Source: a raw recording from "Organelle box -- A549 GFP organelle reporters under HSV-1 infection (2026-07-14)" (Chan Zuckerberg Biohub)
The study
Live A549 human lung adenocarcinoma cells, each well carrying one GFP-tagged organelle marker, are left uninfected or infected with mCherry-tagged herpes simplex virus 1 at MOI 3 and imaged every 3 h on a spinning-disk confocal.

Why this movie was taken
It is one of 18 uninfected fields (wells A4, B4) filmed with this marker, for comparison with 32 infected fields (wells C4, D4). Four panels show one field. Top left: GFP-tagged MAP1LC3B, a marker for autophagosomes, as a maximum projection that may not span the whole cell depth. Top right: label-free phase, one plane. Bottom left: the virus's mCherry channel, one plane; no virus was added here. Bottom right: Hoechst (DNA), one plane. Seven frames at 0, 3, 6, 9, 12, 15 and 18 h, counted from when virus was added to the infected wells; 0.351 µm per pixel. Cells can move, divide or detach unseen between frames. Fluorescence is shown with gamma 0.7 and fixed contrast, and the brightest parts can saturate; bleaching, drift and focus are not corrected. Fields of one well may overlap and are not independent replicates. The field was not chosen for what it shows and may be uneventful.

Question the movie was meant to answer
Without virus, do the GFP-MAP1LC3B signal, cell shape, cell number and nuclei change over 18 h, and if so, how?

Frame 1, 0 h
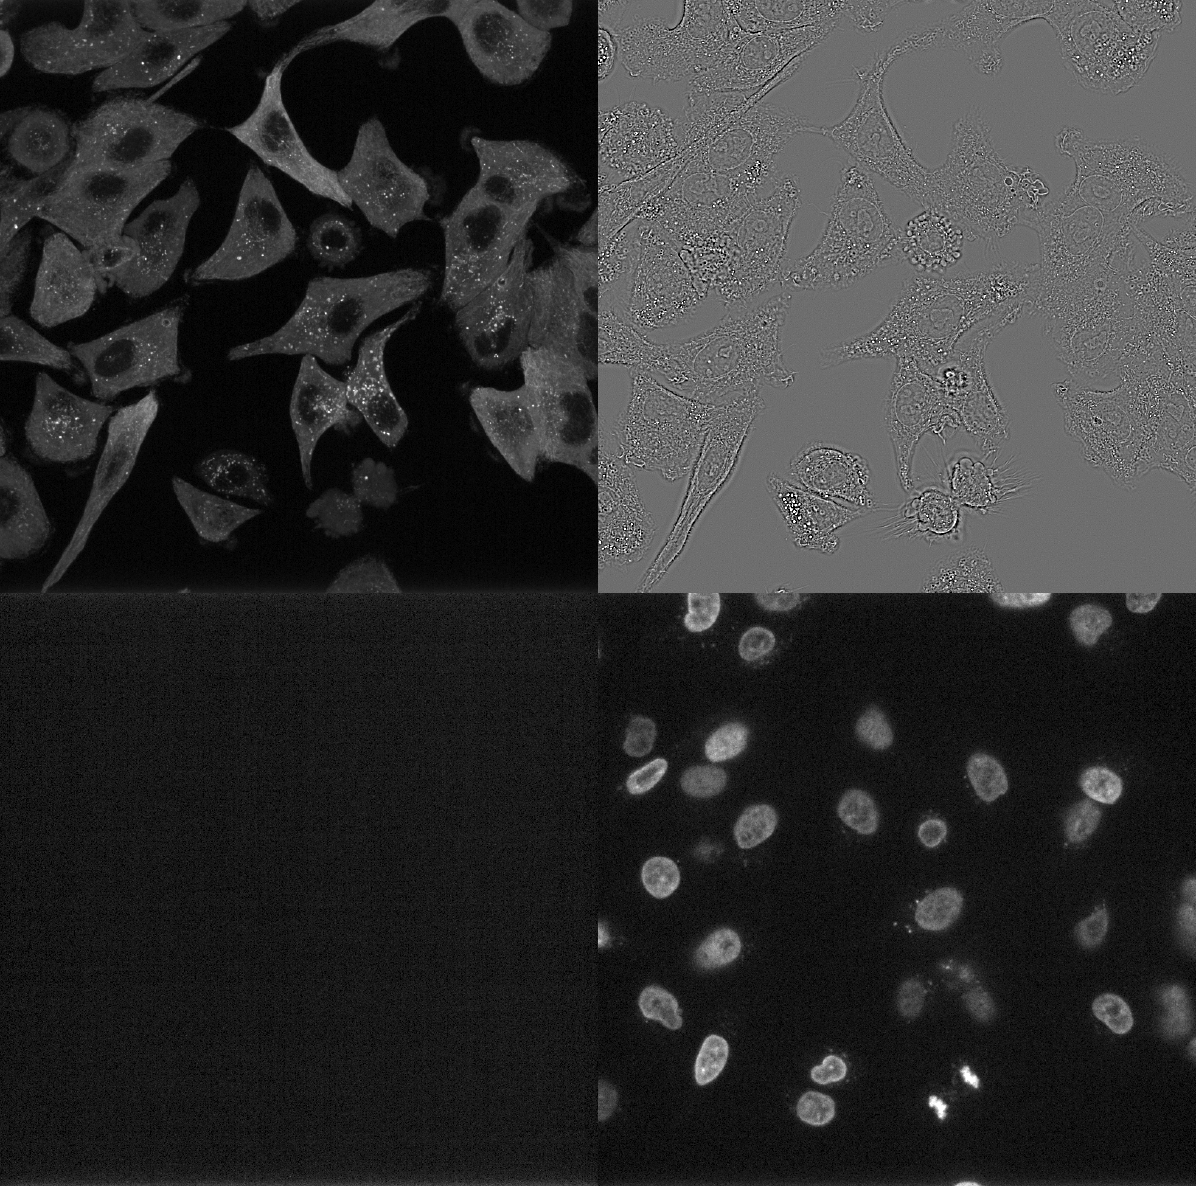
These A549 cells make GFP-MAP1LC3B, which reports on autophagy. Most LC3B is normally soluble. When a membrane forms to enclose cytoplasm, conjugation enzymes attach LC3B to its phosphatidylethanolamine, turning diffuse signal into puncta. Autophagosomes then fuse with lysosomes, where acid quenches GFP, so puncta count reflects formation minus clearance, not flux. From other work, HSV-1 ICP34.5 binds Beclin 1 and restrains autophagy; this uninfected field gives the baseline for judging such effects.

At 0 h the cells are spread, subconfluent and apparently healthy, with mostly oval, smooth nuclei and no mCherry signal above background. LC3B is mainly diffuse in the cytoplasm and weaker over nuclei, with scattered puncta in many cells, consistent with basal autophagy. The level varies: two neighbouring cells below the centre hold dense puncta beside a granular clump with faint extranuclear Hoechst signal, perhaps debris they are engulfing, which could also recruit LC3B. A small round cell with a shrunken nucleus and a ring of puncta may be stressed or poorly attached.

The population is cycling: two adjacent rounded cells carry compact, bright chromatin bars and retraction fibres, probably sisters in late mitosis, with dim LC3B and few puncta.

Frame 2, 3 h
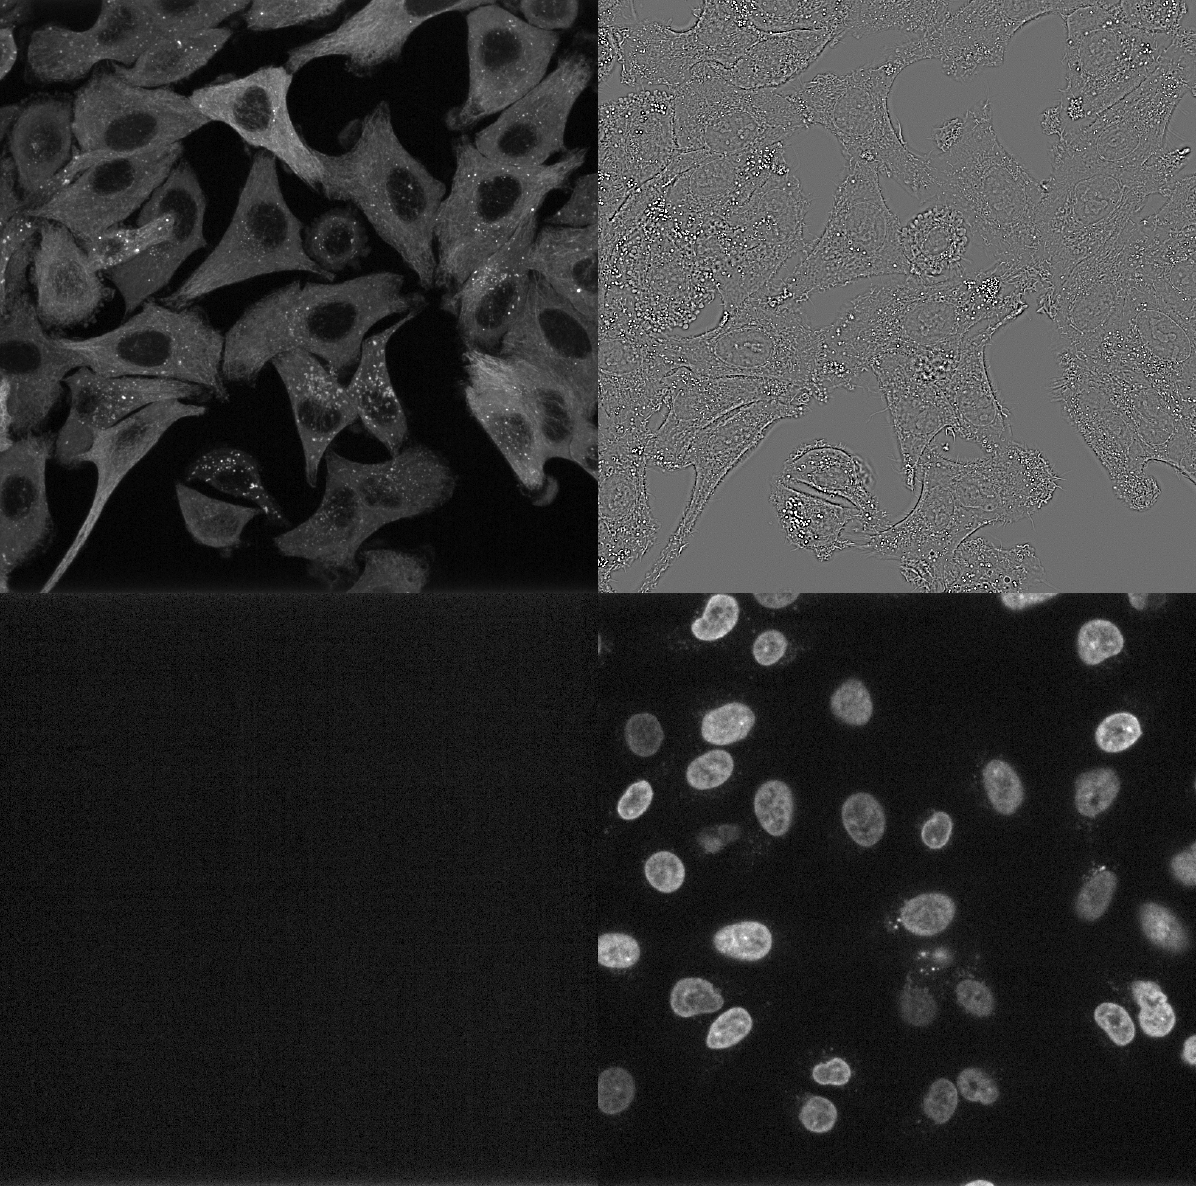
The population is spreading: cell cover rises from about half of the field at 0 h to about two-thirds, much faster than the number of nuclei, so cells are mainly filling the gaps. The dividing pair has completed mitosis. Both cells have respread into flat, touching daughters with ruffled edges, and their chromatin has decondensed into two similar, smooth interphase nuclei, supporting the earlier reading of sisters. Small, mostly faint LC3B puncta have already reappeared in both, from almost none at 0 h, so autophagosomes accumulate again within 3 h of mitotic exit, although flattening also brings more of each cell into the sampled depth.

Elsewhere, autophagosome balance shifts cell by cell. The large central cell has lost most of its puncta, probably because clearance outpaced formation, although a change in the depth sampled could contribute. The two neighbours below it remain rich in puncta, with the granular clump and extranuclear Hoechst specks still between them; this fits continued handling of debris, though engulfment is unproven. The small cell at the lower edge beside its puncta-poor neighbour also keeps bright puncta and an indented nucleus, whereas the small round cell's ring of puncta has faded while it remains round and attached.

mCherry stays at background, so without virus this field is still healthy.

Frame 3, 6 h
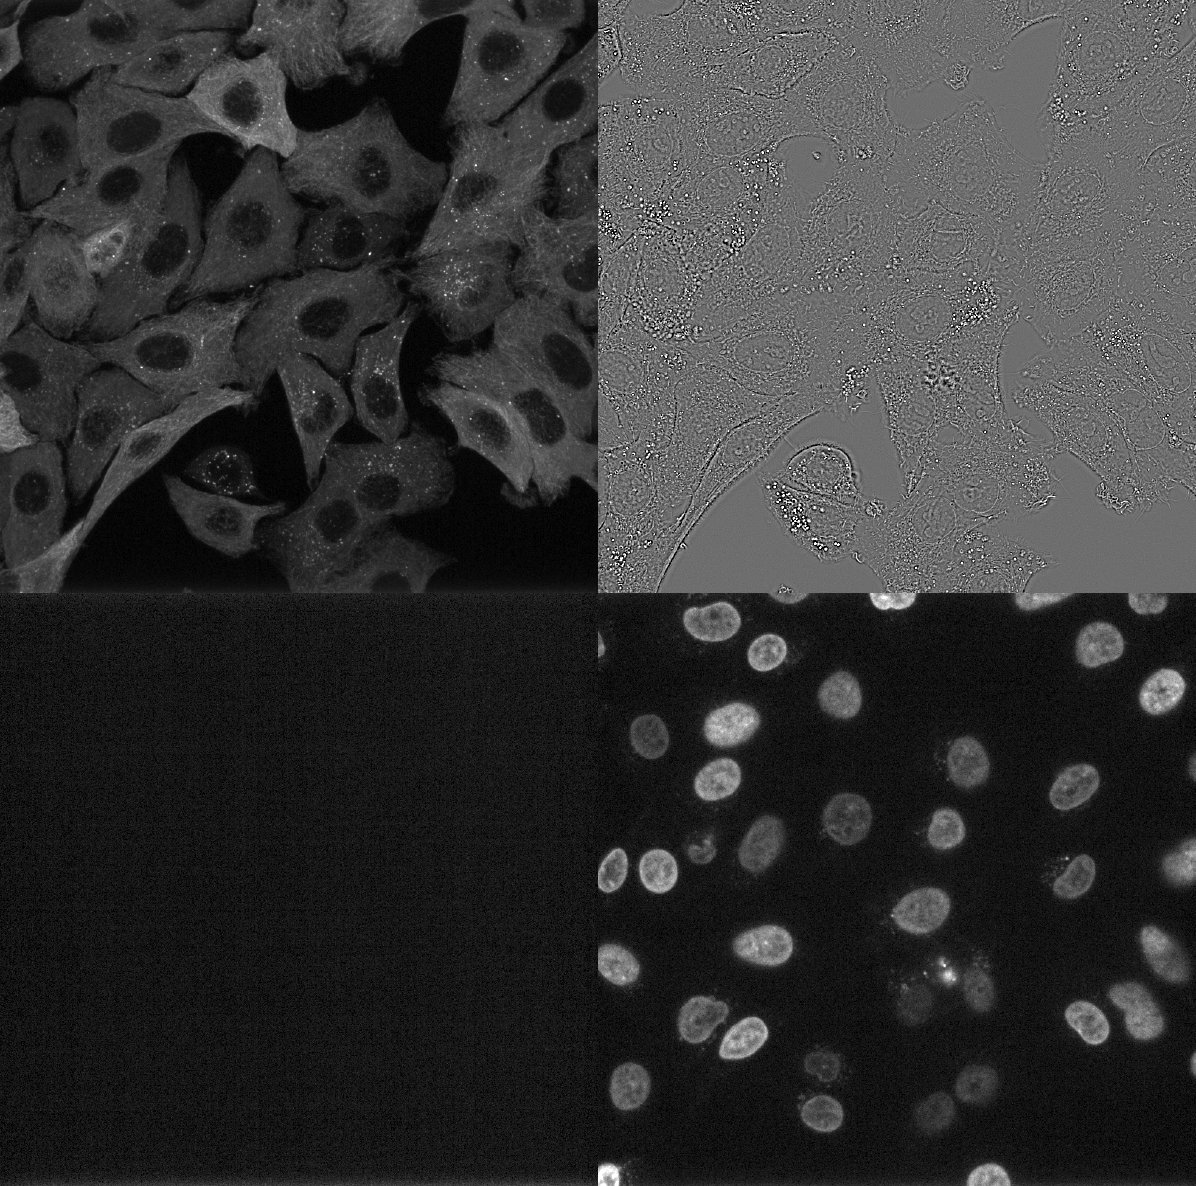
Across the field the autophagosome balance has fallen: LC3B puncta per cell area are about a third lower than at 3 h while diffuse LC3B dims only slightly. Cells are still spreading with broad, ruffled edges, which dilutes puncta over more area, but puncta per nucleus also fall, so clearance probably exceeds formation in many cells; a shift in the depth sampled could contribute.

The small round cell beside the large central cell has recovered rather than detached. It has flattened into the gap and its nucleus has broadened, so stress is less likely and delayed spreading now fits better. In the daughter pair, one cell holds brighter puncta while its sister has fewer, so recovery after mitosis differs even between sisters; in other work, CDK1 restrains autophagosome synthesis in mitosis and it resumes after division (PMC7138195). The two cells flanking the debris have fewer, dimmer puncta, although the extranuclear Hoechst between them is brighter and more compact, so debris alone does not set their LC3B response.

The small cell at the lower edge keeps bright puncta, but its body has rounded and its nucleus is dimmer, perhaps partly lifted out of plane. In the crowded left group, a small LC3B-bright cell has contracted around an irregular, compact nucleus; it may be stressed, dying, or squeezed between or inside its neighbours. mCherry remains at background, so neither change reflects detectable infection.

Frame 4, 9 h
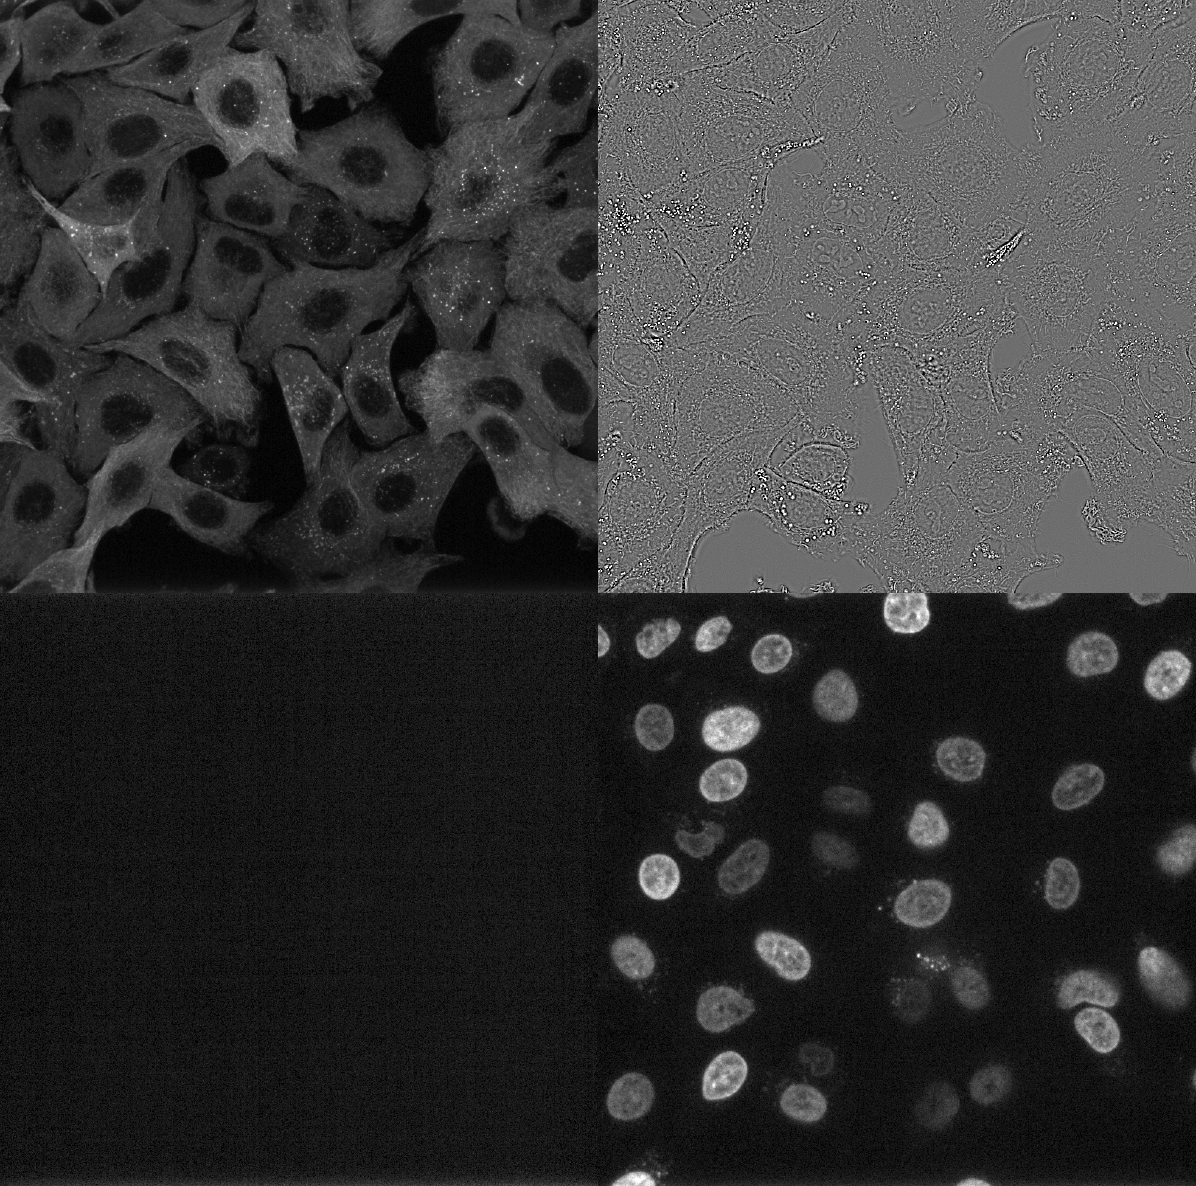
The population is still proliferating. The broad cell on the left flank of the recovered small cell has been replaced by two smaller touching cells, each with a smaller, dim nucleus, so it almost certainly divided and respread within this 3 h gap. At the upper left, a bilobed nucleus has likewise given way to two smaller ones, probably a second division. The newly formed central pair shows mostly diffuse LC3B.

The small LC3B-bright cell in the left group has spread and sent out long processes, so it is alive. Its nucleus has roughly doubled in area since 6 h but is bent into a crescent, as if around a vacuole or an enclosed body.

A large cell on the right now holds two to three times as many puncta, while the small lower cell has lost much of its bright signal, so autophagosome balance is still set cell by cell. The extranuclear Hoechst clump appears as discrete specks, as it did at 3 h; in a single plane this may be focus rather than digestion. Contact adds to nuclear deformation: a migrating cell's nucleus, already notched at 3 and 6 h, now bends more deeply around its neighbour's. mCherry stays at background.

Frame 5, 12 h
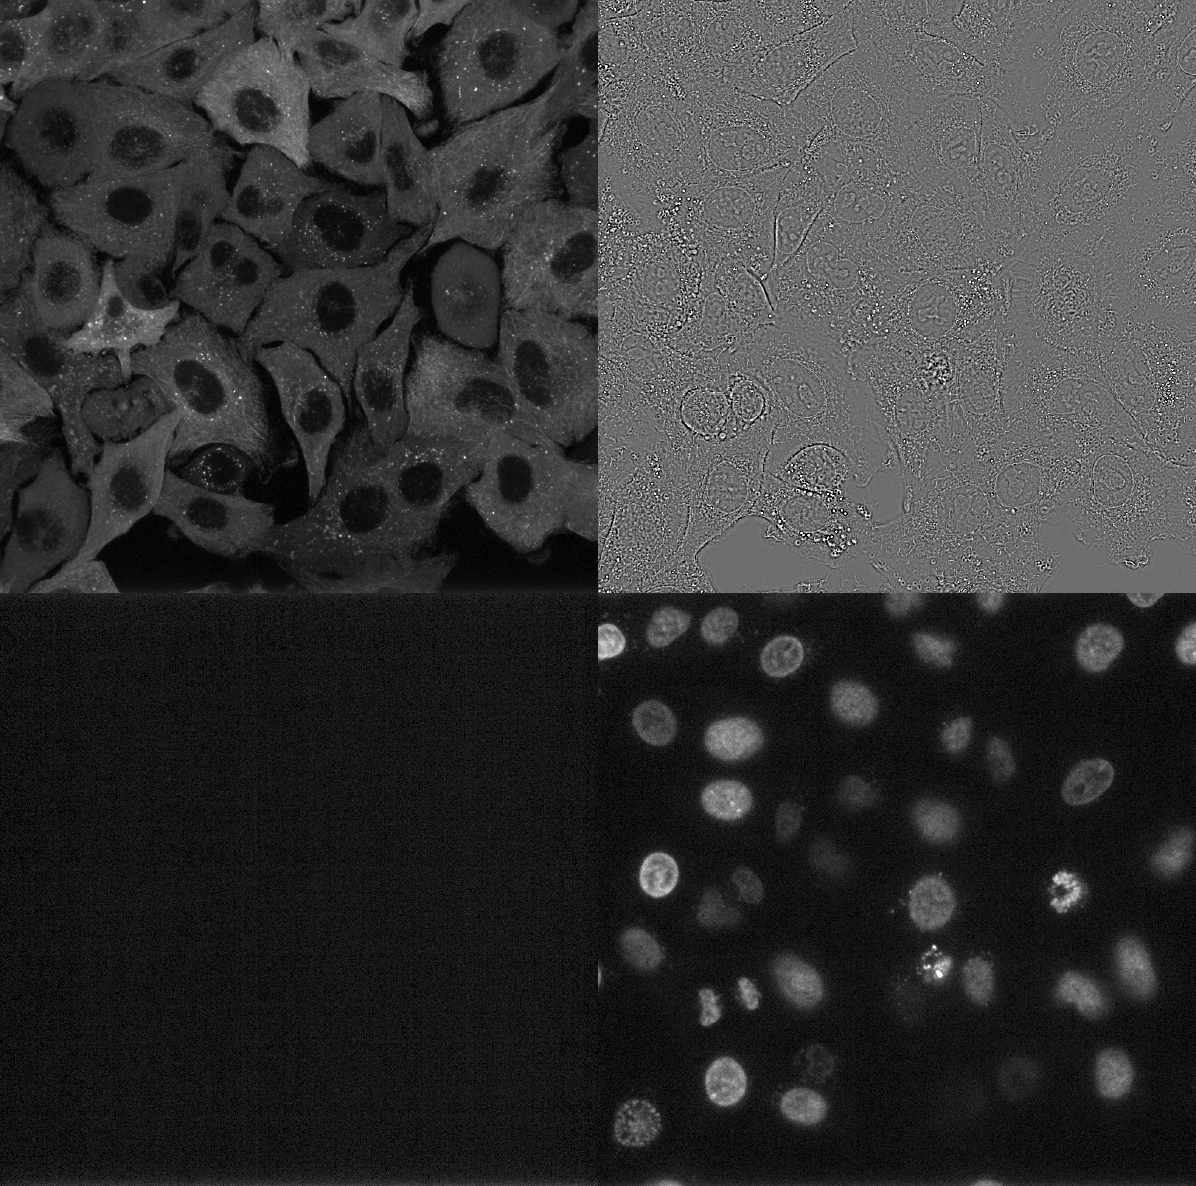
Proliferation dominates this interval, with several cells caught at different stages of mitosis. A lower-left nucleus has condensed into fine chromatin speckles, consistent with prophase. A right-hand cell has a chromatin rosette typical of prometaphase, and LC3B now fills its former nuclear shadow, as expected once the nuclear envelope breaks down. That cell had puncta at 9 h and now has almost none. This fits reports that autophagosome synthesis stops in mitosis (PMC7138195), but others find fewer puncta with flux still active (PMC5129964), so faster clearance is possible too. At left, two separated chromatin bars in a furrowing cell mark late anaphase or telophase.

Other cells divided unseen. The broad upper-central cell has become two smaller ones. The long cell beside the LC3B-bright left cell has too, its single nucleus of about 245 µm² replaced by two of about 100 µm². A large cell at the upper edge probably divided as well.

Autophagosome balance remains transient: the large right-hand cell has lost more than half of its puncta without dividing, the recovered small cell's puncta have brightened, and the small lower cell, still rounded, has regained bright ones. The debris Hoechst is brighter and clumped; focus may contribute. The bent nucleus has partly relaxed as its neighbour moved away but keeps a notch. mCherry stays at background.

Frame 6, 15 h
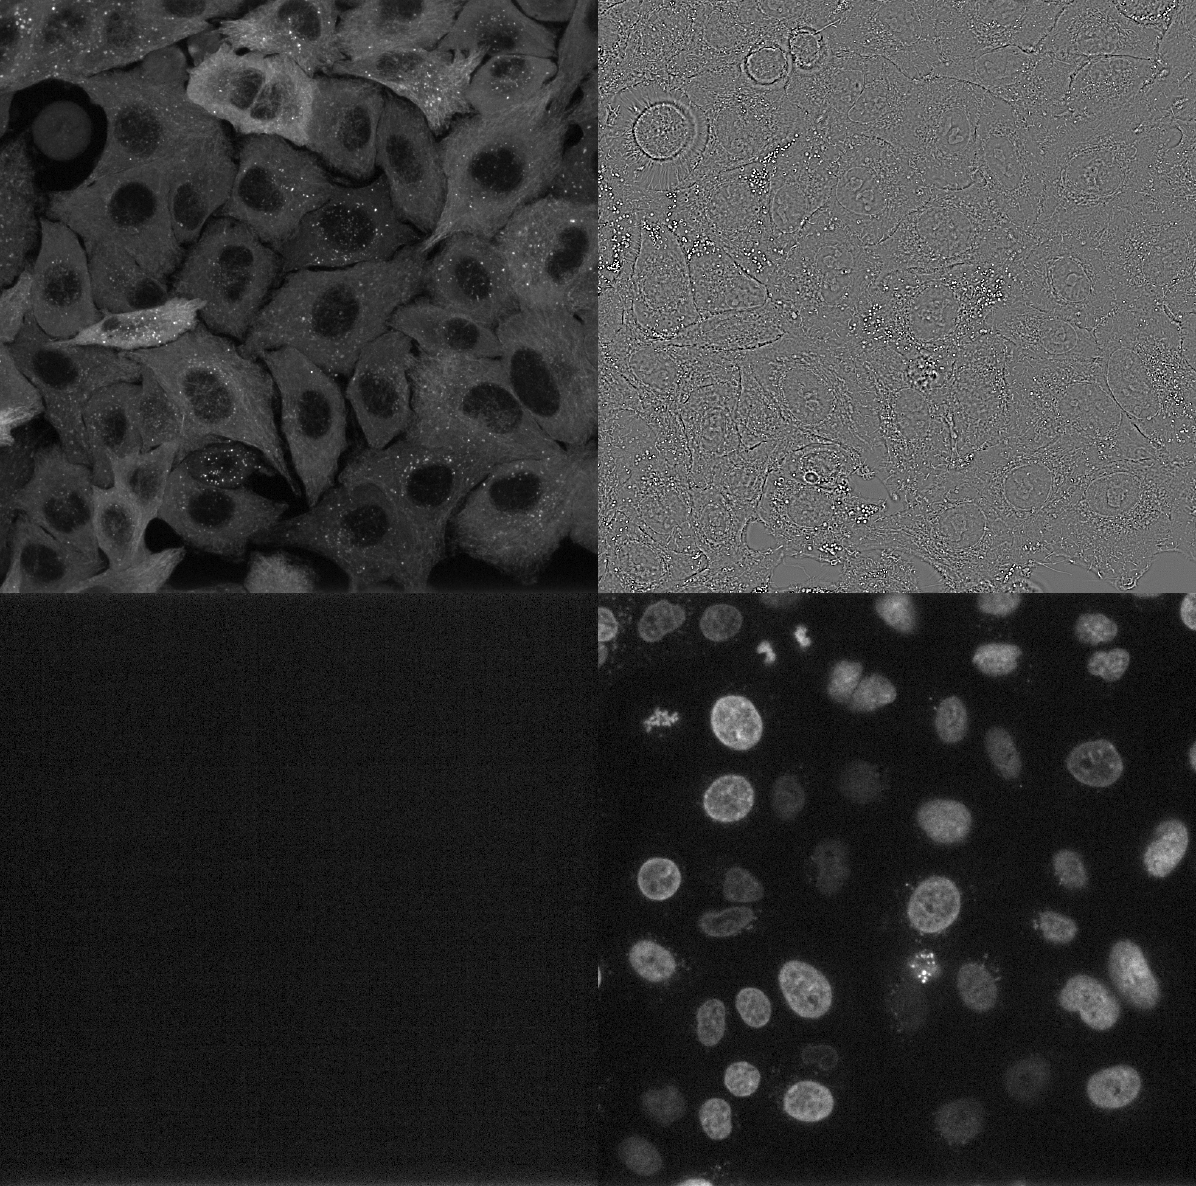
Cell division continues to drive this field, and the mitoses seen at 12 h have been completed. The right-hand prometaphase cell has become two smaller, respread cells with decondensed nuclei, and LC3B puncta are returning in them. The left telophase pair has also flattened into interphase daughters, and two small nuclei near the lower-left prophase cell fit its division. The large upper-right cell and a lower-left neighbour have each been replaced by two cells, so they probably divided unseen.

New divisions have begun. An upper-left cell has rounded onto retraction fibres with condensed chromatin. Its LC3B is diffuse without obvious puncta, but it already had almost none at 9 and 12 h, so it says little about mitotic control of autophagosomes. Nearby, separated chromatin bars mark late anaphase or telophase. The LC3B-bright upper cell now holds two abutting nuclei; this could be recent division with unresolved cytokinesis or a binucleate cell.

Puncta remain heterogeneous: the small lower cell has gained bright ones while becoming less round, and the large right-hand cell has lost nearly all of its own. The abnormal LC3B-bright left cell has elongated and keeps its puncta, so it and the small lower cell are both still alive. The debris persists. mCherry stays at background.

